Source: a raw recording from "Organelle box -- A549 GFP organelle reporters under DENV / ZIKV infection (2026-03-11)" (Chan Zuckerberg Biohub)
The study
Live A549 human lung adenocarcinoma cells, each well carrying one GFP-tagged organelle marker, are imaged in 3D every 6 h on a spinning-disk confocal, either uninfected (two replicate wells) or infected with Dengue or Zika virus.

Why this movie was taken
It is one of nine fields from the Dengue well (C4) with this marker; Zika (D4) and uninfected (A4, B4) fields share its layout, scale and fixed contrast. Nobody chose it for what it shows. Left panel: GFP-tagged RPL36, a ribosome marker, as a maximum projection that may not span the cells' whole depth, shown with gamma 0.7; the brightest parts can saturate. Right panel: label-free phase of the same field, one plane. Scale 0.353 µm per pixel. There are only 4 frames, at 0, 6, 12 and 18 h after the first; filming began a few hours after virus was added, dose not given. No channel shows which cells are infected. Cells can move, divide or detach unseen between frames. Bleaching, drift and focus are not corrected. Fields of one well may overlap and are not independent replicates.

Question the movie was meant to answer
Do the distribution and brightness of the ribosome marker, or the cells' shape and number, change over 18 h in the Dengue-infected well, and if so how?

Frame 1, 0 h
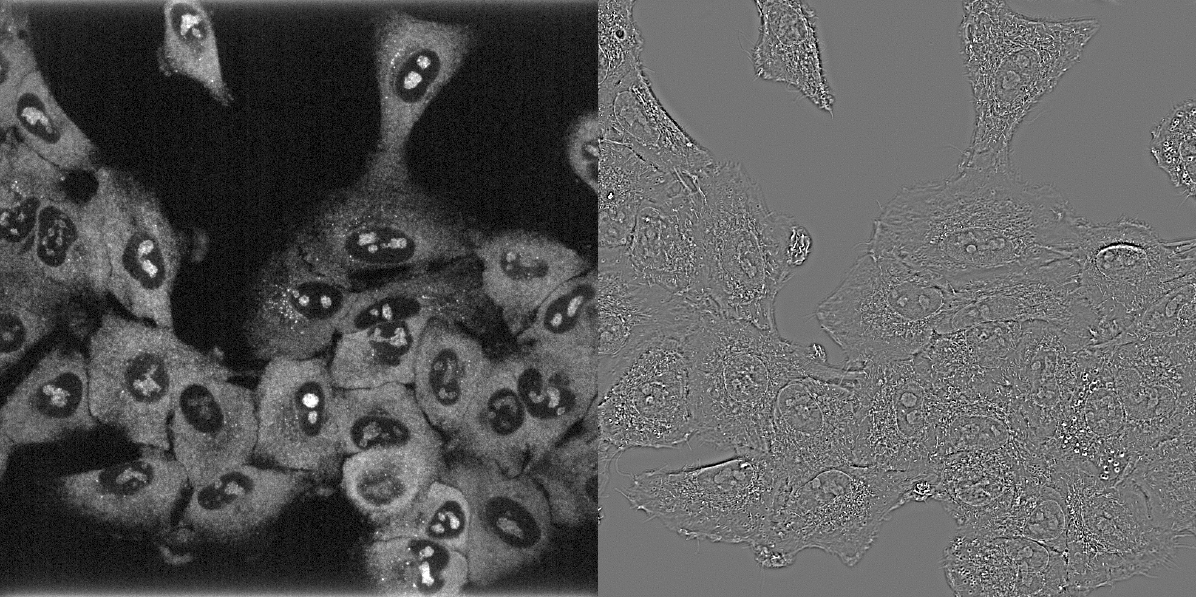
These A549 cells are making and using ribosomes, and GFP-RPL36, a large-subunit protein, marks both ends of that process. RPL36 is made in the cytoplasm, imported into the nucleus and built into pre-60S particles in nucleoli, which are then exported for translation. The frame fits this route: nucleoli are brightest, the cytoplasm is filled with a finely grained signal from mostly mature subunits, and the nucleoplasm is dark, as expected if little RPL36 lingers there between import, assembly and export.

Dengue's RNA genome is translated by host ribosomes at the ER, and in other work its replication compartments gather near the nucleus and its capsid protein partly enters nuclei and nucleoli. The experiment asks whether infection shifts this ribosome distribution or harms the cells.

A few hours after virus addition, most cells are spread and joined in an epithelial sheet with open gaps, and I see no clear damage. Nucleoli already vary, from lobed to compact and very bright to faint, probably reflecting differences in ribosome production or cell-cycle stage. One rounder cell has bright cytoplasm and diffuse nucleoli, perhaps near division. Puncta beside one nucleus could be lysosomes or autofluorescence. None of this identifies infected cells; it is the baseline.

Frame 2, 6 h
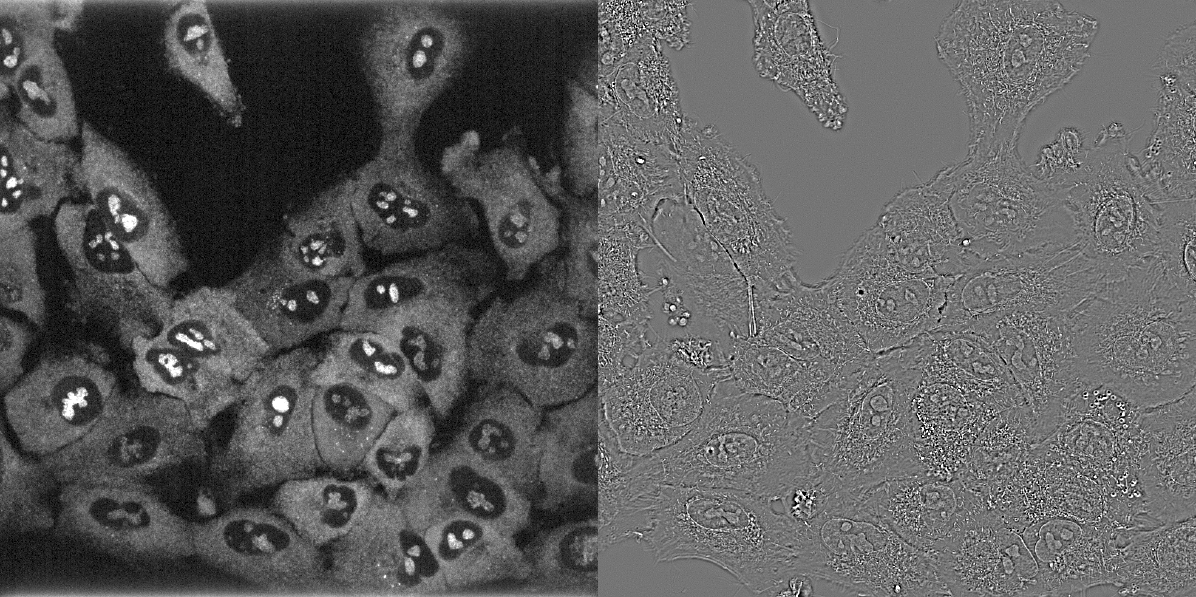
The sheet is still actively rearranging. Over 6 h, cells have migrated and spread into part of the open space and along the lower margin, while new gaps have opened elsewhere. Most keep flat bodies and intact nuclei, so there is no widespread cell death here. One cell newly in the upper gap has rounded lobes at its edge, which could be blebs or a neighbouring fragment.

Ribosome assembly evidently continues: RPL36 keeps its nucleolus-cytoplasm partition and the nucleoplasm stays dark. Several nucleoli look brighter against slightly dimmer cytoplasm, perhaps from increased assembly, slower pre-60S export or flatter cells; focus could also contribute. The cell with one large, round nucleolus keeps that form, suggesting a stable state, whereas two adjacent nuclei with similarly bright nucleoli may be recent daughters or one binucleate cell. Perinuclear puncta persist in what appears to be the same cell. None of these changes is specific to Dengue.

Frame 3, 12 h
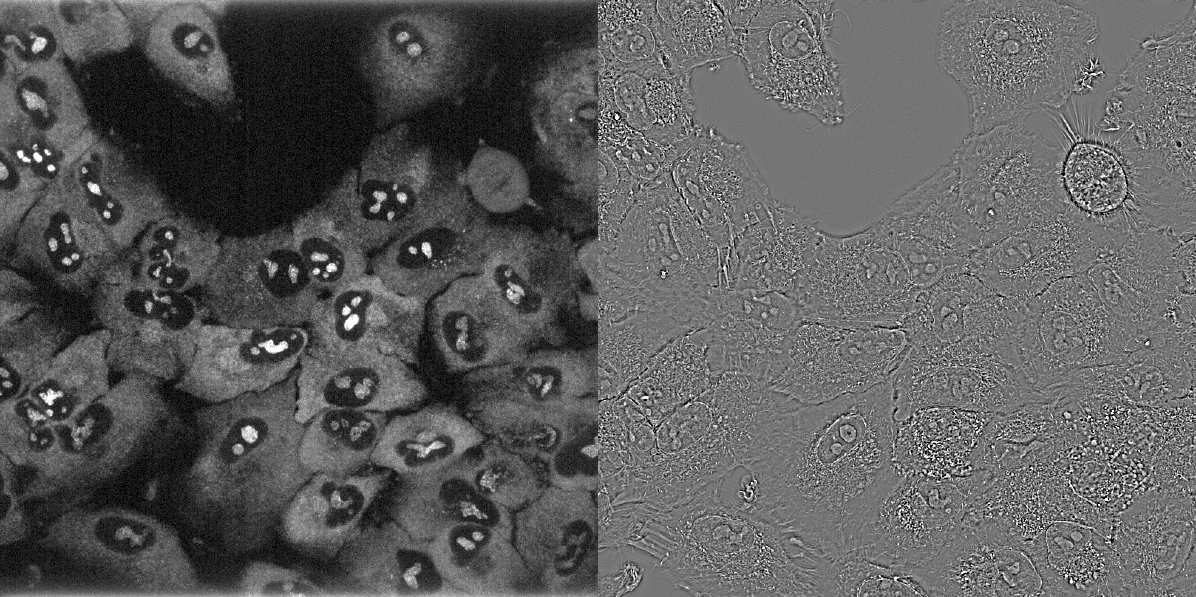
One cell at the edge of the upper gap is in mitosis, very probably metaphase. It has rounded up on retraction fibres and its nucleolus and dark nucleus are gone, which fits dissolution of the nuclear envelope and nucleoli, mixing ribosomal pools. RPL36 is even except for one narrow bar near the middle, about 6 µm long and 2 µm wide, where it is roughly 45% lower: what an aligned chromosome plate seen edge-on would do by excluding ribosomes. The bar and smooth outline argue against blebbing death or simple detachment. It may be the cell that had lobes at 6 h, though the gap in time leaves that uncertain.

Elsewhere ribosome production looks intact: bright nucleoli, dark nucleoplasm and filled cytoplasm persist. The cell with the large round nucleolus keeps it, somewhat dimmer, so the 6 h brightening was not a steady trend. Indented nuclei existed at 6 h too, so they are not a new Dengue sign.

Cells continue to migrate and narrow the gap. The clearest puncta now lie beside a neighbouring nucleus that had a few at 0 h and almost none at 6 h, while those of the original cell have largely faded. Puncta thus seem to come and go within cells.

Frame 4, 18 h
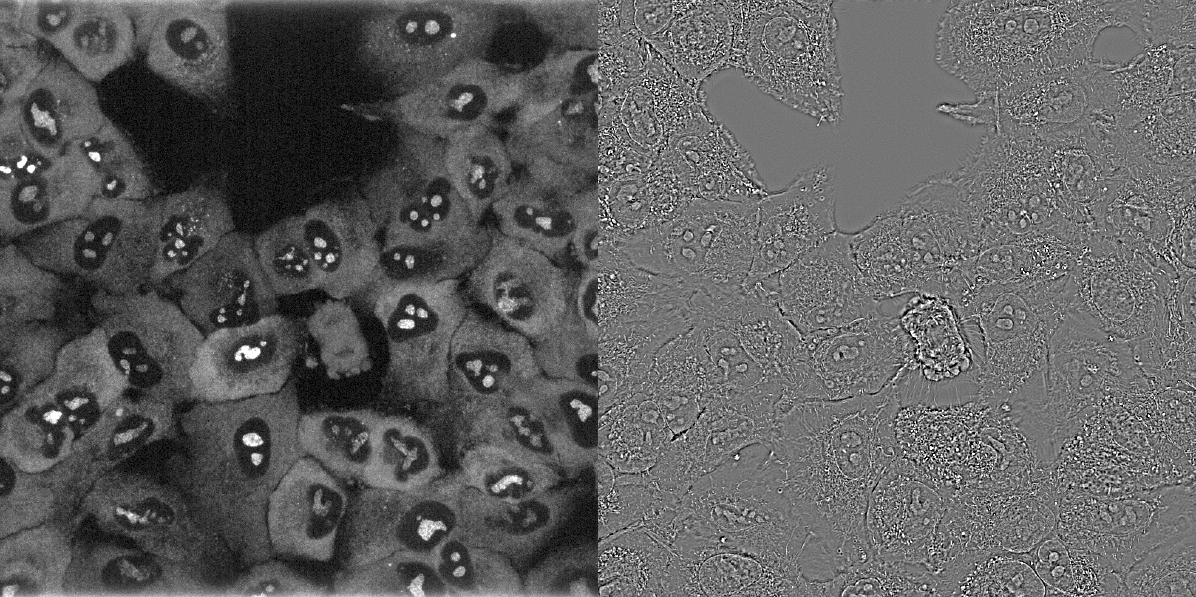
A cell within the sheet is dividing, very probably in anaphase. It has rounded up on retraction fibres in a newly opened space, and its RPL36 is even except for two parallel bars lying across the cell's long axis about 12 µm apart, where it is some 40% lower. Two separating chromosome masses that exclude ribosomes would look like this. The cell is elongated but shows no clear furrow. Blebs at its ends fit the loss of cortical actomyosin from the poles known in human anaphase cells [PMC8490981], so early blebbing death is now the weaker reading.

The metaphase-like cell from 12 h is gone from the gap edge. Two flat cells with nucleoli now flank its place and are plausible daughters that have rebuilt nucleoli after mitosis, but detachment or migration cannot be excluded.

Elsewhere, ribosome assembly appears to continue, with RPL36 still split between nucleoli and cytoplasm. Two neighbouring nuclei near the gap share one cytoplasm without a clear boundary, so this may be a binucleate cell. They are not traceable to the bright pair of 6 h: their nucleoli are smaller and rounder.

Cells keep filling the upper gap's right side. On its left, cells end in a straight free margin. The upper one already had it at 12 h and the sheet below crosses the same line unbroken, so it is probably a true cell edge.

Over 18 h, I see no sustained ribosome redistribution or widespread cell loss. Without an infection marker, this field alone cannot exclude a Dengue effect.

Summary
Ribosome production links cytoplasm and nucleus. RPL36 is made in the cytoplasm, imported, built into pre-60S particles in nucleoli and exported for translation. Dengue depends on these ribosomes to translate its genome.

At all four times, interphase A549 cells keep bright nucleoli, dark nucleoplasm and filled cytoplasm, which fits continued ribosome assembly, although steady images cannot measure its rate. The brightest nucleoli brighten at 6 h and partly fall back, with no steady trend.

The cells meanwhile migrate, rearrange their sheet and narrow the upper gap. Cell cover grows from roughly 60% to 80% of the field, and nuclei in view rise from roughly 28 to 45, through division, immigration or both.

A gap-edge cell at 12 h rounds up with a single RPL36-poor bar, as in metaphase, and a sheet cell at 18 h carries two such bars 12 µm apart, as in anaphase. So cells in this well still divide. Two flat cells at the first one's place at 18 h may be its daughters. Six-hour gaps leave the identity of most cells uncertain, and the bright nuclear pair at 6 h cannot be matched to the paired nuclei seen later.

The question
The movie answers partly. Comparing 0 with 18 h, RPL36 keeps its nucleolus-cytoplasm distribution. The area of saturated, mostly nucleolar signal rises about fivefold at 6 h and is still about threefold at 18 h, partly because more cells are in view; two of three uninfected fields also rise. Median signal over cell-covered area falls about 12%, and by 16-24% in those uninfected fields, so spreading, bleaching or focus could explain it. Most cells stay flat and joined; the clear shape changes are the two mitotic cells. Nuclei become more numerous, and I see no widespread loss, though individual deaths could be missed. The uninfected fields also fill their gaps and keep the same RPL36 pattern, so nothing here is clearly specific to Dengue. In two other fields of this Dengue well, a few cells hold clusters of large RPL36-free vacuoles at 18 h; I see none here or in the three uninfected fields. Infected cells are unmarked, so whether the virus causes them is open, and subtle intensity changes need measurement with focus controlled.

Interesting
First, neighbouring cells differ strongly in nucleolar form, from faint and lobed to compact and bright. One cell with a large round nucleolus and a smaller companion is recognisable from 0 to 18 h; the large one stays near 20-26 µm², brightest at 6 h. This could reflect ribosome output, cell cycle or stress; the variation is clear, its cause unknown. Nascent-rRNA labelling with cycle and Dengue markers would test this.

Second, a few cells are packed with phase-contrasting granules, most clearly from 6 to 18 h; one may have fainter nucleoli. The granules could be lipid droplets, lamellar bodies or vacuoles. I am confident of the granularity, but not of the nucleolar link; strongly granular cells also occur in the uninfected wells. Lipid and lysosome dyes with Dengue staining would help.

Third, the 18 h cell combines end blebs with two RPL36-poor bars across its axis. Anaphase is very likely, because the bars are parallel and evenly placed and the 12 h cell shows the single bar expected before it; death is now the weaker reading. DNA labelling and imaging every few minutes would confirm this and show when nucleoli regain RPL36.

